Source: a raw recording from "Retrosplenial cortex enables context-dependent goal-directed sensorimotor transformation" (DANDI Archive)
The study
Thirsty head-fixed mice lick for water within 1 s of a brief single-whisker deflection, rewarded only under one of two background noises that alternate every 20 trials; licking after a tone is always rewarded. The authors ask how context changes the flow of cortical activity from sensation to movement.

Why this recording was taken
It is one of many imaging sessions; others include calcium-insensitive controls. An awake female's left dorsal cortex is filmed through the skull by widefield fluorescence. GCaMP6f in layer 2/3 excitatory neurons (line inferred) brightens with population calcium; blood volume and movement also alter brightness. One dF/F panel, each pixel's 25th percentile subtracted, -2.0% black to +4.1% white, no haemodynamic correction applied here. Anterior right, lateral up, midline along the bottom; top right corner outside the brain. Approximate atlas positions (x,y %): whisker S1 36,42; whisker S2 34,26; auditory 26,18; tongue/jaw S1 61,41; tongue/jaw M1 74,52; anterolateral motor 80,66; whisker M1/M2 70,81; retrosplenial 43,90. 200 frames, 0.15 s each (15 raw frames averaged), 0-29.85 s; 27.8 µm pixels. Brown noise (whisker rewarded): whisker 2.9 s, lick ~3.4 s, water; tone 17.8 s, lick ~18.3 s, water; no-stimulus trial 29.8 s, lick after the clip. Other movements are not listed. Single cells are not resolved.

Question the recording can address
Where and when does cortical fluorescence change around the whisker deflection, the tone and licking, and at other times?

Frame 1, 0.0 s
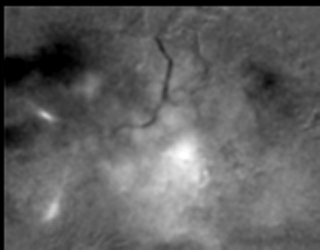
This is the left dorsal cortex of an awake, thirsty mouse, with retrosplenial cortex along the midline, whisker and tongue/jaw somatosensory areas more lateral, auditory cortex at the posterolateral edge, and motor fields in front. Layer 2/3 excitatory neurons probably supply most of the GCaMP6f signal: spikes and strong depolarisation let calcium in, so each patch reports pooled activity of many cells, smoothed over a few hundred milliseconds. From other work, a whisker deflection reaches S1 and S2 through the thalamus within tens of milliseconds and then spreads to whisker motor cortex, while licking engages tongue/jaw areas. The experiment asks how context gates that passage; here brown noise makes the whisker touch worth a lick.

Nearly three seconds before the touch, the cortex is already unevenly active. A medial parietal patch, between tongue/jaw S1 and the midline, is the most elevated and grades toward the midline. It probably lies in limb or trunk somatosensory cortex, so posture or paw movement could drive it, though no movement is recorded here. Whisker S1 is near mid-level, while cortex around and behind the auditory area, and an anterolateral patch, sit low. The dark branching line and posterior streaks are probably vessels, where blood volume and movement alter brightness without any neuronal change.

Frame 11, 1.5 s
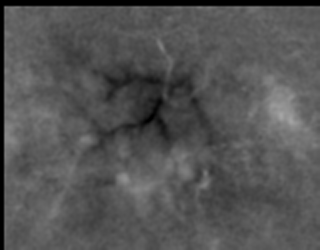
Before any touch, the medial parietal cortex runs through a spontaneous burst of activity and then quietens. The single raised patch becomes a row of three foci by 0.3 s, probably limb-to-trunk somatosensory and posterior parietal cortex, and a brief spot flares just behind whisker S2. By 0.5-0.8 s a more diffuse rise covers much of the posterior and medial cortex, reaching about 4% above baseline in parietal cortex at 0.6 s. Recurrent excitation could spread it, with an unlisted movement or an arousal shift as possible triggers.

Most of the rise collapses by 1.1 s and only faint remnants survive at 1.5 s. GCaMP6f decay allows this, but the sharp change in surface texture suggests brain movement contributes.

Meanwhile, branches around whisker and tongue/jaw S1 darken progressively from 1.1 s. Dilating arteries are the likely cause: extra blood absorbs light, and neurovascular coupling typically lags activity by about a second. The low signal there therefore need not mean silenced neurons. A patch at the lateral frontal edge, well lateral to the anterolateral motor area, was low earlier and is now modestly elevated.

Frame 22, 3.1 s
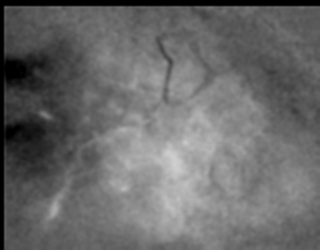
Posterior and central cortex first falls quiet, then whisker cortex responds to the touch just ahead of a much broader activation. The signal sinks over 1.7-2.1 s in whisker S1, whisker S2 and medial parietal cortex, with the dark arterial branches still visible, so incoming blood and reduced firing probably both contribute. Tongue/jaw S1 recovers first, and by 2.4-2.9 s it and neighbouring frontal cortex rise while whisker S1 and posterior cortex stay low, perhaps with an unlisted mouth movement.

At 3.0 s, just after the touch, whisker S1 rises by about 0.8% and whisker S2 by about 0.5% while medial parietal cortex does not change. Its place and timing fit the thalamic whisker input expected from other work. Tongue/jaw S1 dips at the same time, which resembles the brief suppression of orofacial cortex reported after a whisker cue in a delayed-lick task (PMC8285666), though one trial cannot show that the touch caused it.

By 3.1 s, still before the lick, medial parietal cortex has leapt by about 2% and overtaken whisker S1, with medial frontal cortex raised too. Body movement or lick preparation could recruit them. Dark patches at the posterior edge suggest that brain movement begins here.

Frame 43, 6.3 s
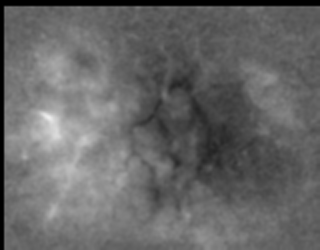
Around the rewarded lick, activity is strongest in medial parietal cortex, probably limb somatosensory cortex, with tongue/jaw S1 raised about half as much. By 3.6 s, just after the lick, this patch dominates. It holds until about 4.2 s, fades by 5.0 s, then flares again as a compact focus at 5.6-5.9 s and is gone by 6.3 s. Limb or postural movement could drive both bursts, but none is recorded; calcium cannot separate such feedback from motor commands.

Whisker S1 and posterior cortex share a broad elevation by 4.2 s, so no private touch response stands out any longer. Tongue/jaw S1 and neighbouring frontal cortex fall by 4.8 s. Fine wrinkling over lateral cortex starts at about 3.6 s and stops at about 5.5 s, so the brain was probably shifting during a bout of drinking, and the second parietal flare begins as that ends.

At 6.3 s, frontal-central cortex is low among dark vessel branches, while posterior cortex and a strip at the lateral frontal edge stay raised. Blood following the earlier activity probably deepens this frontal low, with reduced firing also possible.

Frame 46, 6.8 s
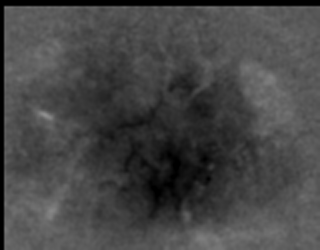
Cortical activity probably subsides here while blood volume rises, so the low that sat in frontal-central cortex now deepens over medial parietal cortex and spreads back through whisker S1. The posterior elevation fades steadily, step by step from 6.3 to 6.8 s, a pace that fits GCaMP6f decay after firing slackens, with no sign of a new burst.

Decay alone explains less well why medial parietal cortex becomes the lowest region: it flared at 5.7 s, and about a second later is when neurovascular coupling would typically bring extra, light-absorbing blood. Dark branches lengthening from tongue/jaw S1 toward whisker S1, and new ones in parietal cortex, support arterial dilation. Real suppression of firing could add to it, and the two cannot be separated without haemodynamic correction.

The anterolateral frontal strip holds its modest elevation and the midline margin stays near mid-level, so this is a regional change, not a uniform dimming. The lingering posterolateral streak is probably a vessel edge.

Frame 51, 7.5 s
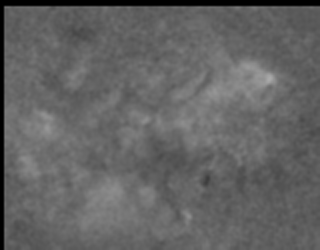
The cortex recovers from its low with no listed stimulus, as blood drains, firing resumes, or both. Auditory cortex and its surroundings brighten slightly at 6.9 s, with a small focus at the anterior edge of whisker S1 that lasts until 7.0 s and is gone by 7.2 s. Ongoing activity or unrecorded whisking could produce such a brief focus.

The medial parietal low then fills in, from about 1.6% below baseline at 6.9 s to just above it at 7.5 s. That speed does not settle the cause, because fluorescence in a calcium-insensitive control mouse of this study can rise as fast. The parietal and whisker S1 vessel branches fade over the same steps, which favours blood leaving, and resumed firing could add to it.

By 7.5 s the patch at the lateral frontal edge has strengthened and extends toward tongue/jaw S1, while a posteromedial patch, probably visual or posterior parietal cortex, rises as well. An arousal change or movement could recruit both.

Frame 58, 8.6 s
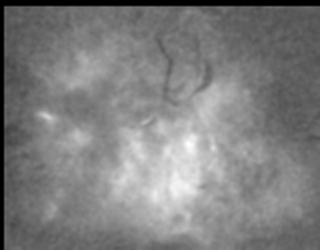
The cortex builds a new burst with no listed stimulus, starting in face-related areas and ending in medial parietal cortex. At 7.8 s activity extends from the lateral frontal edge into tongue/jaw S1 and the anterior edge of whisker S1, while the posteromedial rise fades. Auditory cortex then strengthens over 8.1-8.4 s with no tone playing; self-made sound or spontaneous activity could explain it. Much of whisker S1 stays low, so this is not a touch-like response.

Medial parietal cortex, probably limb and trunk somatosensory, climbs steeply from 8.2 s and by 8.6 s is the strongest region, with weaker elevation spreading posteriorly and into medial frontal cortex, and whisker S1's low partly filling. It gains more than 2% in 0.3 s, faster than the quiet-period changes of a calcium-insensitive control mouse, so calcium entry fits it better than draining blood. A mouth movement followed by a limb or postural one could produce the order, as could a wave spreading through cortical connections. A new posterior sliver at 8.6 s suggests that brain movement contributes.

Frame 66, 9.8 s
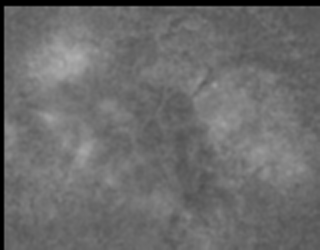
The spontaneous burst peaks as a compact focus in medial parietal cortex, probably limb somatosensory cortex, then shuts down quickly. Activity broadens at 8.7 s, when whisker S1 also climbs to about 2.4%, then the strongest parietal firing concentrates in this focus at 9.0-9.2 s while its surroundings weaken; whisker S1 stays raised at 9.0 s with a focus of its own. Limb or postural movement combined with whisking could drive both, though none is recorded and no touch is listed. The bright posterior streaks and lateral wrinkles at 8.7 s, gone by 9.0 s, suggest brain movement.

The parietal signal collapses between 9.2 and 9.6 s, fast but compatible with GCaMP6f decay. By 9.8 s it lies below its surroundings, in a low reaching toward tongue/jaw S1. This repeats the burst-then-low sequence of 5.7-6.8 s, so incoming blood could contribute, alongside reduced firing.

Auditory cortex, quiet at 9.0 s, brightens separately from 9.3 s, peaks at 9.6 s and fades, with no tone listed. Tongue/jaw M1 and anterolateral motor cortex remain modestly elevated, so the shutdown is regional.

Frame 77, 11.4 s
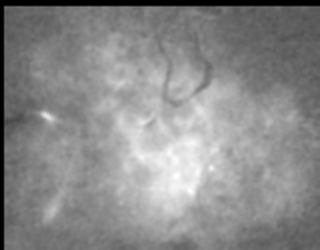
The medial parietal cortex, probably limb and trunk somatosensory, completes its low and then fires another strong burst, about as large as the earlier ones, with no listed stimulus. The low deepens and widens into whisker S1 by 10.1 s, about a second after the previous peak, as expected if incoming blood adds to reduced firing. Small posterior foci, probably visual or posterior parietal cortex, come and go meanwhile.

Recovery starts in front: tongue/jaw M1 and anterolateral motor cortex strengthen over 10.5-10.8 s while the parietal low fills. By 11.1 s the rise includes tongue/jaw S1 and auditory cortex; parietal cortex then surges to about 3.6% by 11.4 s while tongue/jaw areas and whisker S1 keep rising and auditory cortex eases. This face-before-limb order resembles 7.8-8.6 s, so a repeated movement sequence or spreading cortical excitation is possible, though two repeats cannot exclude chance and no movement is recorded.

So steep a surge fits calcium entry, but new posterior slivers suggest that brain movement contributes.

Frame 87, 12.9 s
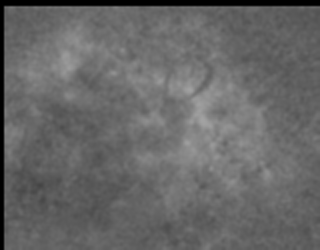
The burst in medial parietal cortex, probably limb and trunk somatosensory, stays high for over a second and draws in more sensory areas before shutting down. At 11.7 s it condenses into an intense anterior focus, while a band through whisker S1 and a spot in auditory cortex light up, with weaker posterior patches. No touch or tone is listed, so self-generated whisking and body movement could drive these areas together, as could spontaneous recurrent activity.

The anterior focus fades by 11.8 s. By 12.2-12.3 s parietal activity rises again with its strongest part further back and toward the midline, suggesting that a neighbouring population, perhaps trunk or posterior parietal, takes over. It weakens to a small focus at 12.6 s.

By 12.9 s parietal and posterior cortex have dropped together, leaving modest signal near auditory cortex and medial to tongue/jaw S1. A joint pause in firing could drive this quick fall, with blood following the 11.4-11.7 s peak adding to it. Posterior slivers returning briefly at 12.3-12.4 s suggest brain movement.

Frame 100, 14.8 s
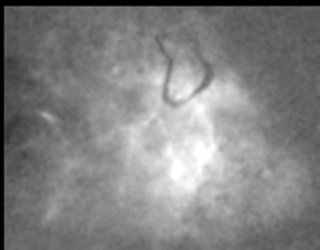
The medial parietal cortex, probably limb and trunk somatosensory, again passes through a low before firing another intense burst, with no listed stimulus. Auditory cortex brightens at 13.2 s with no tone listed, while parietal cortex sinks. By 13.5 s the auditory rise has collapsed and the parietal low is deepest. This is about 1.2 s after the 12.3 s activity, so blood could contribute, as could a pause in firing. Cortex near whisker S2 and just behind tongue/jaw M1 stays low longer, and a small auditory focus flares at 13.9 s.

A moderate parietal rise returns by 14.1-14.3 s. It eases by 14.6 s as tongue/jaw S1 strengthens, then surges by 14.8 s together with tongue/jaw S1, which is almost as strong, with weaker elevation in frontal and posterior cortex. Parietal cortex rising first argues against a fixed face-before-limb order. An unrecorded body movement or recurrent excitation could drive the surge; the returning posterior sliver suggests brain movement adds to it.

Vessel branches medial to tongue/jaw S1 turn paler from 14.1 s. Arteries that narrow hold less light-absorbing blood, and vasoconstriction can raise even calcium-insensitive fluorescence (PMC12119086), so part of the tongue/jaw S1 rise may be vascular.

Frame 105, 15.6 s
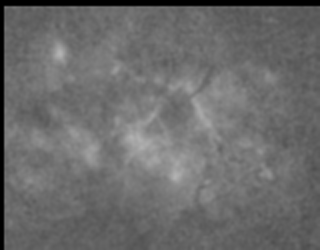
The burst in medial parietal cortex, probably limb and trunk somatosensory, contracts to its core and shuts down. Its anterior part and the weaker frontal and posterior elevation fade first, mostly by 15.2 s, while a compact medial focus, perhaps hindlimb, stays intense until 15.3 s. A second focus appears at 15.0 s between it and whisker S1, probably trunk or posterior parietal, so a neighbouring population joins late, as at 12.2 s. Sustained local recurrent firing or continuing limb feedback could keep the core active, though no movement is recorded.

Both foci then drop to faint remnants by 15.6 s, a fall that fits GCaMP6f decay after firing stops. Tissue medial to tongue/jaw S1 fades faster than its surroundings but is still slightly above baseline, and the vessel branches on either side remain pale, so arteries flooding with blood are not evident there yet.

Meanwhile, posterior patches, probably visual cortex, rise modestly from 15.5 s, and a small focus appears near auditory cortex at 15.6 s with no tone listed. The lost posterior sliver suggests the brain is settling back.

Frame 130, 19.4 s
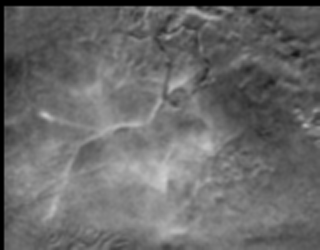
The cortex goes quiet, recovers in front, then activates broadly around the tone and rewarded lick. By 16.2 s medial parietal and central cortex have sunk together, probably as firing pauses; the branches beside tongue/jaw S1 stay pale, so arterial filling is not evident there. A focus between whisker S1 and medial parietal cortex, perhaps trunk, flares at 16.4-16.7 s, and auditory cortex at 16.5 and 17.0 s. Tongue/jaw and anterolateral motor cortex strengthen by 17.4 s, before the tone, so the sound cannot have caused that rise; the branches grow paler too, so less blood may add to it.

After the tone, a small patch beside auditory cortex gains about 0.7% at 18.0 s. Flares of similar size came before the tone, so it is only a candidate response. At 18.1 s, before the lick, medial parietal cortex jumps to 2.7% with neighbouring frontal areas. The touch trial produced a similar pattern at 3.1 s, so lick preparation or body movement shared by both trials probably contributes more than either sense alone.

After the lick, at 18.8 s, the peak lies just medial to tongue/jaw S1, perhaps forelimb cortex. By 19.4 s it has weakened and tongue/jaw M1 and its surroundings are low, as after the first lick. Posterior slivers, and lateral wrinkling from about 18.5 s, suggest that brain movement during drinking distorts these amplitudes.

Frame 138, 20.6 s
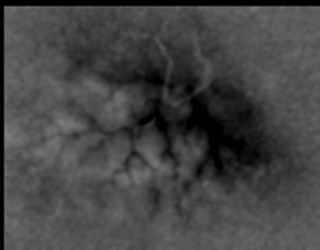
Blood probably floods the face sensorimotor cortex now, about two seconds after the rewarded lick, while the accompanying activity winds down. Dark branches appear at 20.0 s and thicken steadily to 20.6 s, spreading from tongue/jaw S1 into medial parietal cortex and toward tongue/jaw M1, while tissue between many parietal branches stays near mid-level. This tree-like pattern fits dilating arteries better than neuronal silencing, and its lag after the 18.8 s peak suits neurovascular coupling. The tongue/jaw M1 low was already present at 19.4 s, so reduced firing may contribute there.

Medial parietal cortex, probably limb and trunk somatosensory, holds near 2% over 19.4-19.6 s and about 1.4% until 20.2 s, then fades to faint remnants by 20.6 s. Postural movement during drinking could sustain it. A small focus just behind whisker S1 and S2 peaks near 20.0 s with no stimulus listed; unrecorded whisking could drive it.

The lateral wrinkling and bright vessel edges vanish abruptly between 19.8 and 20.0 s, suggesting the brain settled back.

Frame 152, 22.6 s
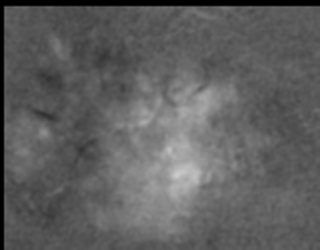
The sensorimotor cortex reaches a very deep low, recovers over about a second, then fires a fresh burst with no listed stimulus. Between 20.6 and 20.9 s, medial parietal tissue between the arteries drops below the display floor, and by 21.3 s the low extends into posterior cortex, probably visual. Blood spreading from dilated arteries into finer vessels probably deepens it. Parietal cortex is still about 1.2% low at 21.6 s and nears baseline only by 22.3 s, with dark branches visible until about 21.9 s, a pace that fits draining blood; paused firing could add to the low.

A small spot at the lateral frontal edge stays near or above baseline from 20.9 s, but anterolateral motor cortex itself is deeply low and lifts only from 21.3 s, alongside tongue/jaw M1, while posterior cortex lags. Anterior whisker S1 and tongue/jaw S1 are modestly raised by 22.4 s, alongside a posterior patch.

Medial parietal cortex, probably hindlimb or trunk, then surges by 22.6 s, with activity reaching tongue/jaw S1. Calcium entry fits this speed; body movement or recurrent excitation could trigger it.

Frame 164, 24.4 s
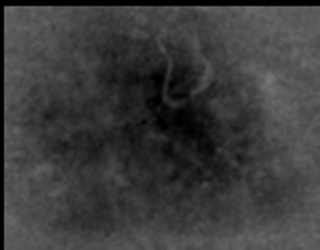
The medial parietal cortex, probably limb and trunk somatosensory, sustains this burst for over a second, then shuts down with most of the sensory cortex. Its strongest firing shifts between neighbouring populations: an anterior focus intensifies by 23.1-23.3 s, a more medial one peaks at 23.6-23.7 s, and a posterior one joins at 23.9 s and lingers at 24.1 s. Whisker and tongue/jaw S1 join the broad peak with no touch listed, so body and face movement could drive it, as could spreading recurrent excitation. Lateral wrinkling, strongest at 22.9-23.1 s, suggests that the brain, and so perhaps the animal, moved as the burst built. A focus just behind whisker S2 flares briefly at 24.1 s.

The low begins medial to tongue/jaw S1 at 24.1 s and engulfs parietal cortex and whisker S1 by 24.4 s, with anterolateral motor cortex falling less and a patch at the lateral frontal edge spared. The low is smooth rather than tree-like, so a shared pause in firing probably contributes, but falls almost this fast occur in a calcium-insensitive control mouse, so blood may account for much of it.

The tongue/jaw S1 vessel loop stays paler than the darkened tissue, as expected of a vessel whose own signal changes little.

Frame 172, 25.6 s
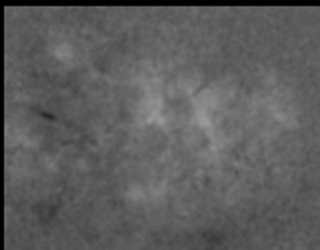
The sensory cortex completes a broad low, then recovers from front to back with no listed stimulus. By 24.9 s the low has moved backward, leaving medial parietal and posterior cortex, probably including visual areas, darkest. Blood following the 23.6-23.9 s peak probably deepens it. Most of it refills between 24.9 and 25.2 s, when whisker S1 and tongue/jaw S1 each gain about 1.7%; many neurons may have resumed firing together, but a calcium-insensitive control mouse shows changes almost this fast, so blood or movement could account for much of it. Posterior cortex recovers last, while the patch at the lateral frontal edge stays raised throughout; anterolateral motor cortex itself was low and recovers with the rest.

Two foci emerge by 25.2 s, one at the anteromedial edge of whisker S1 and one medial to tongue/jaw S1, and strengthen by 25.6 s. Unrecorded face or forelimb movement could drive them, as could recurrent excitation, but both lie along vessel branches flanking tongue/jaw S1, so narrowing arteries may contribute. Auditory cortex flares at 25.4 s with no tone listed and weakens by 25.6 s, when a modest posteromedial patch, perhaps posterior parietal or retrosplenial, appears.

The pale vessel loop disappears as the tissue recovers, supporting the view that its contrast follows tissue signal rather than movement.

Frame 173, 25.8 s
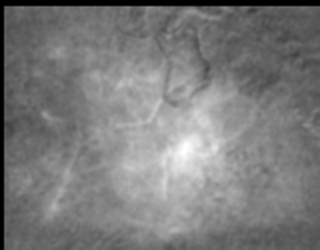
The medial parietal cortex, probably limb somatosensory, ignites a new burst within one 0.15 s step, with no stimulus listed. The most intense firing appears medial to the two foci of 25.6 s and roughly between them, so a neighbouring population takes the lead rather than either focus simply growing. A weaker rise covers whisker S1, cortex medial to tongue/jaw S1 and more posterior parietal cortex. A sudden limb or postural movement with whisking could recruit these areas together, as could recurrent excitation; no movement is recorded.

Parietal cortex gains about 2% in this single step, more than twice any step seen in quiet periods of a calcium-insensitive control mouse, and the compact core does not follow a vessel outline, so calcium entry probably drives it. Brain movement probably distorts the amplitudes, however: the posterior sliver flips from dark to pale and lateral wrinkles return. The tongue/jaw S1 loop turns dark simply because the tissue around it brightens.

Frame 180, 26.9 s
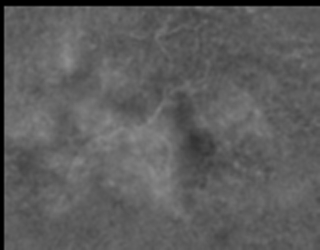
The medial parietal burst, probably in limb and trunk somatosensory cortex, recruits its neighbours within 0.3 s and then shuts down from its core. The core intensifies at 25.9 s as a second focus appears behind whisker S1, perhaps trunk or posterior parietal cortex. By 26.1 s activity fills whisker S1 and reaches toward tongue/jaw M1. The posterior sliver and lateral wrinkles have vanished by then, so brain movement does not explain this breadth; recurrent excitation or unrecorded body movement could.

At 26.4 s the strongest firing lies further back and medially, while a band from auditory cortex toward whisker S2 brightens with no tone listed.

Most of this collapses by 26.7 s. A low opens along the former core and deepens by 26.9 s, and whisker S1 dims too, while adjacent posterior parietal cortex stays modestly raised. Paused firing probably begins the fall, with blood arriving nearly a second after the peak deepening it. The tongue/jaw S1 loop turns from dark to pale as the tissue dims, again partly following tissue signal.

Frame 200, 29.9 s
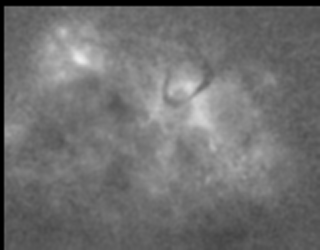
The cortex runs further bursts with no listed stimulus, and the last ends in face and auditory areas instead of medial parietal cortex. Parietal cortex lifts briefly at 27.0 s, eases by 27.3 s as lateral and anterolateral frontal cortex darken, then surges again by 27.6 s. Auditory cortex peaks at 27.8 s, and by 27.9 s the strongest activity forms an arc from auditory cortex behind whisker S1 into posterior parietal cortex, perhaps spreading recurrent excitation.

A low then opens around whisker S1 at 28.1-28.2 s and reaches medial parietal cortex by 28.5-28.7 s. Paused firing could start it, with blood deepening it, while a small strip at the lateral frontal edge stays raised.

By 29.4 s a broad rise is strongest around tongue/jaw S1. Whisker S1 and parietal cortex have eased by 29.9 s, but tongue/jaw S1 and auditory cortex stay high. This precedes the no-stimulus trial, so its onset did not trigger the rise; mouth movement or lick preparation could. The auditory focus needs no tone. Vessel branches beside tongue/jaw S1 turn pale from 28.8 s without any surface wrinkling, so narrowed arteries, rather than brain movement, may add to this rise.

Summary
In the mouse's dorsal cortex, layer 2/3 populations probably fire in brief, shared bursts. GCaMP6f reports them as summed calcium, mixed with blood absorption and brain movement. Medial parietal cortex, probably limb and trunk somatosensory, dominated the movie. It peaked near 0.6, 3.9, 5.7, 8.7-9.2, 11.4, 14.8, 18.3-19.2, 23.7 and 26.4 s at 3-4% above baseline, often spreading into whisker S1, tongue/jaw S1 or posterior cortex. The strongest activity sometimes moved to a neighbouring population, as at 12.2 and 23.3-23.9 s. Its steepest onsets gained over 2% in 0.3 s, faster than quiet periods of a calcium-insensitive control mouse, so calcium probably drives them.

Lows usually followed, deepest near 20.9-21.3 s. Vessel branches darkened most about 1.2 s after parietal activity, clearest at 20.0-20.6 s, as dilating arteries would. Most lows filled at speeds the control mouse also shows, so paused firing is possible but not demonstrated. Pale branches (14.1-17.8, 28.8-29.9 s) suggest arteries also narrowed. Lateral wrinkling marked brain movement just after both licks (3.6-5.4, 18.5-19.8 s). The last burst differed: by 29.9 s tongue/jaw S1 and auditory cortex were high while parietal cortex had eased. Unrecorded movement, arousal changes and recurrent excitation could all drive such bursts.

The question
The movie answers this partly. At 3.0 s, just after the touch, whisker S1 and S2 rose before medial parietal cortex, the most whisker-specific step of the clip; other recordings of this dataset rise around whisker S1 at the same delay. By 3.1 s, still before the lick, parietal and medial frontal cortex had joined and overtaken it. After the tone, a small patch beside auditory cortex rose at 18.0 s, no more than at 16.5 and 17.0 s without a tone, and parietal and frontal cortex were raised at 18.1 s, before the lick. Around both licks activity was strongest in or near medial parietal cortex, and tongue/jaw areas later fell (4.8, 19.4 s). Comparable bursts without a listed stimulus (11.4, 14.8, 22.6 s) prevent assigning the broad rises to touch, tone or licking. One trial each, 0.15 s steps and uncorrected blood and movement limit the sensory sequence. Context cannot be tested, since only brown noise occurs.

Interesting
1. Medial parietal bursts recur every 2-5 s and are usually followed by a low. Bouts of movement, or a cortical cycle of excitation and pause, could produce this, with blood shaping the lows. I am confident of the recurrence, but unsure of its cause. Body video, haemodynamic correction and the calcium-insensitive controls would separate movement, blood and firing.

2. A patch at the lateral frontal edge often stays raised through lows (2.1-2.4, 20.9, 24.4-25.2 s). It lies well lateral to anterolateral motor cortex, which sank with tongue/jaw cortex at 20.9 and 24.9 s, so it need not hold a motor state. It may receive less blood-related dimming or reflect the brain's edge, and it darkens during brain movement. I am confident of the separation, not of its origin. Lag analysis across sessions, with electrical recordings, would test it.

3. Auditory cortex brightens without a listed tone (8.4, 9.6, 13.2, 13.9, 16.5, 17.0, 25.4, 27.8, 29.9 s), so the small rise after the tone is ambiguous. Self-made sounds, movement signals or spontaneous activity could explain the flares; some mouse auditory neurons change with spontaneous whisking (PMC13326863). I am fairly sure of the flares, less of the area, because whisker S2 lies nearby. Tone mapping, a microphone and face video, and tone-aligned averages would help.

